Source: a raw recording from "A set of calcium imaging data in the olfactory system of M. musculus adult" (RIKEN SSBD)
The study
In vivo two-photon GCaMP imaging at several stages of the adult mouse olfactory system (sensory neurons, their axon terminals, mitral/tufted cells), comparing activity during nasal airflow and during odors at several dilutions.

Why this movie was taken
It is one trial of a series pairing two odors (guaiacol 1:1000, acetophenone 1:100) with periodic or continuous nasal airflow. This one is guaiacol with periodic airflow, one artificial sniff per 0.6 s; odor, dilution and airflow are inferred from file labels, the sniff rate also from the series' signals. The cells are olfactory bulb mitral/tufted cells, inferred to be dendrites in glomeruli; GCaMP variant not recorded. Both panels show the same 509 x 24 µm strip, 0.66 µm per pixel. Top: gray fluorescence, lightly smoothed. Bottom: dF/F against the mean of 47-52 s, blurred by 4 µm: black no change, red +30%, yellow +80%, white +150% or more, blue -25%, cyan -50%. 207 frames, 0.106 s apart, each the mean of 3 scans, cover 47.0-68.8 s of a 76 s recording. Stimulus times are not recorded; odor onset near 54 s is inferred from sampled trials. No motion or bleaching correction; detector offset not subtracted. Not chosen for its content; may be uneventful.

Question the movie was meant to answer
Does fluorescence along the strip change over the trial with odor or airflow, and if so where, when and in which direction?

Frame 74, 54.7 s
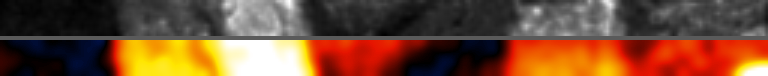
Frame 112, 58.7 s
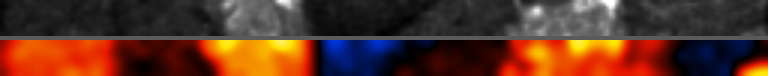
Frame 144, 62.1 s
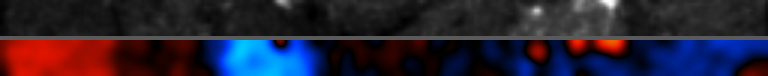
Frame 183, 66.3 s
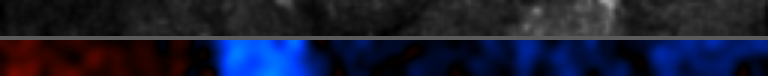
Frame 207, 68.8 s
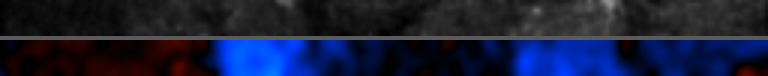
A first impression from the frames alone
Glomerulus-specific deep suppression after odor, with loss of the airflow pulse. Seen: both bright glomeruli fall below their pre-odor means by about 61 s. The dimmer stays near -40% with a sniff swing of about 3%, while its outer neighbour, across a sharp border, keeps nearly its full airflow pulse. By the end the dimmer has regained only part of its pulse. Lost airflow, bleaching and whole-field motion do not fit such sharp borders. Established: adaptation of sensory neurons and presynaptic GABA-B inhibition can both weaken glomerular input. Inference: strong odor drive leaves that glomerulus temporarily unable to report airflow, so mechanical and odor signals probably share an exhausted or inhibited step. Earlier notes report that after acetophenone only the excited glomerulus lost its pulse.

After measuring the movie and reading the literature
Smell mutes a glomerulus's airflow signal afterwards
In one strip of a mouse's olfactory bulb, after a few seconds of odor some regions stop following the rhythm of air through the nose for several seconds, while others, including one strongly excited by one of the two odors, keep following it.

What is untested comes first. These movies show only mitral/tufted calcium in one strip, with two periodic trials per odor, one continuous trial per odor, no blank and no drug. They can show where the airflow pulse is lost, not why.

Before odor, most of the strip brightens with each artificial sniff. After guaiacol the dimmer bright region (R2) falls well below its earlier mean, its sniff amplitude drops to about 10%, and by the end it has regained 39%. The brighter region (R5) keeps about half. R2's outer neighbour (R1) keeps 82%, rising to 98%. Pre-odor windows vary by about 10%, so the losses in R2 and R5 are far outside noise, and R1's early dip is small but real. Sub-regions agree, and motion is at most half a pixel.

It repeats. R2 falls to 0.09-0.13 of its pulse in 4 of 4 periodic trials. R5 is the best control: guaiacol excites it and halves the later pulse (2 of 2); acetophenone lowers its signal and leaves the pulse at 1.03 and 0.93 (2 of 2). The same tissue and airflow thus give different outcomes for two odors. In continuous airflow R5 returns to baseline after guaiacol (1 of 1), so its fall under sniffing appears to be mainly missing sniff-driven activity.

The first reader proposed that strong odor drive exhausts or inhibits a shared step. Excitation does favour loss: large losses occur in 11 of 18 excited region-trials and 2 of 10 others, and absolute peak rise correlates with loss (-0.51, p=0.006, non-independent rows). It is not the whole rule. After acetophenone, R1 and R2 rise by the same fraction, yet R1's pulse grows and R2's nearly vanishes (2 of 2), and R6 loses three quarters with little net excitation (2 of 2). R1's absolute rise is half of R2's, so a threshold on absolute activity could explain that pair but not R6.

I prefer sensory neuron adaptation (about 50%, inferred). The nearest paper I opened, PMC4585128, attributes odor habituation of M/T glomeruli to the periphery over minutes; left as new are the airflow probe, the seconds scale and the region differences. Presynaptic inhibition, lingering odor and M/T rundown remain open. In R2 pulse and mean shrink together, so a calcium floor may exaggerate its loss, but R0 has a reduced pulse while above baseline (2 of 2). Averaging and excerpting cannot create a loss confined to some regions; a depth shift cannot be measured.

The likely source, Iwata et al. 2017, could not be opened, and the file label suggests its Figure 8/S8 includes these trials. The observation is solid in this strip; the mechanism is not shown.

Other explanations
(a) Presynaptic (GABA-B/D2) or local glomerular inhibition, about 20%. For: confined to territories; could follow R6's brief peak. Against: R1 keeps its pulse after a +205% rise (2 of 2 acetophenone); must last more than 7 s. Not tested by block.
(b) Odor lingering in mucus, keeping receptors occupied or inhibited, about 15%. For: R0 stays high about 8 s after guaiacol; R2 outlasts acetophenone by 1-3 s. Against: R2 falls below baseline, so the residue would have to inhibit or block firing.
(c) M/T after-hyperpolarisation or rundown, about 10%. For: absolute peak rise correlates with loss, and R1's rise (17.8, 20.1) is about half of R2's (41.5, 42.1). Against: R6 has little net excitation yet loses about 77% (2 of 2 acetophenone).
(d) Indicator floor, focus, motion, bleaching or offset as sole cause, about 5%. For: in R2 and R6 pulse and mean shrink together. Against: R0 above baseline with reduced pulse; R5 depends on odor; shift at most 0.5 px; neighbours differ.

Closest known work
Nearest opened: PMC4585128. After 30 s odor, M/T glomerular odor responses are reduced (70% at 1 min, recovered by 6 min), attributed to sensory neuron adaptation, uniform across response strengths. Same: post-odor loss in M/T glomeruli. Left as new: the probe is clean airflow rather than odor, within seconds, with loss in some regions and none or gain in others in one strip.
PMC8059884 (opened): suppressed M/T calcium often co-occurs with reduced glutamate drive. No post-odor airflow pulse in passages read.
PMC13116878 (opened): basal glomerular activity depends partly on airflow, differs by glomerulus. No brief odor aftermath in passages read.
PMC7335155 (opened): odor antagonism at sensory neurons; supports receptor-level rival.
PMC11908152 (opened): glomerulus-specific suppression during odor.
PMC8691435 (opened): honey bee air and odor superposition; cites Grosmaitre 2007 and Connelly 2015 for mechanosensitivity through odorant receptors.
PMC3027679 (opened): M/T cells locked to pure airflow in rat.
PMC6666444 (Lecoq 2009) and PMC2367229 (Fletcher and Wilson 2003) could not be opened.

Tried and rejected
Drift, repeated frames, clipping: small or absent. Whole-field bleaching or lost airflow: rejected by R1, and by R5 after acetophenone. My own earlier 'odor response does not predict the loss' was too strong: absolute peak rise does (Spearman -0.51, p=0.006), relative rise does not significantly; guaiacol alone gives -0.64 to -0.78 with rises, acetophenone alone nothing (-0.13 to -0.16). Single scaling of R2 mean with amplitude predicts pre-odor means of 13.1-16.5 against 15.8-20.8. 'Only the excited glomerulus loses the pulse after acetophenone': not supported; R6 falls to 0.23 (2 of 2), and excited R1 and R3 do not fall (4 of 4). Measurements against tidy specificity: R1 dips to 0.82, 0.78 after guaiacol (2 of 2); R4, not excited, dips to 0.64, 0.86 after acetophenone (2 of 2) and rises to 1.37, 1.99 after guaiacol; R3 rises once (1.43). R4 pulses out of phase with the rest and may not be a comparable glomerulus.

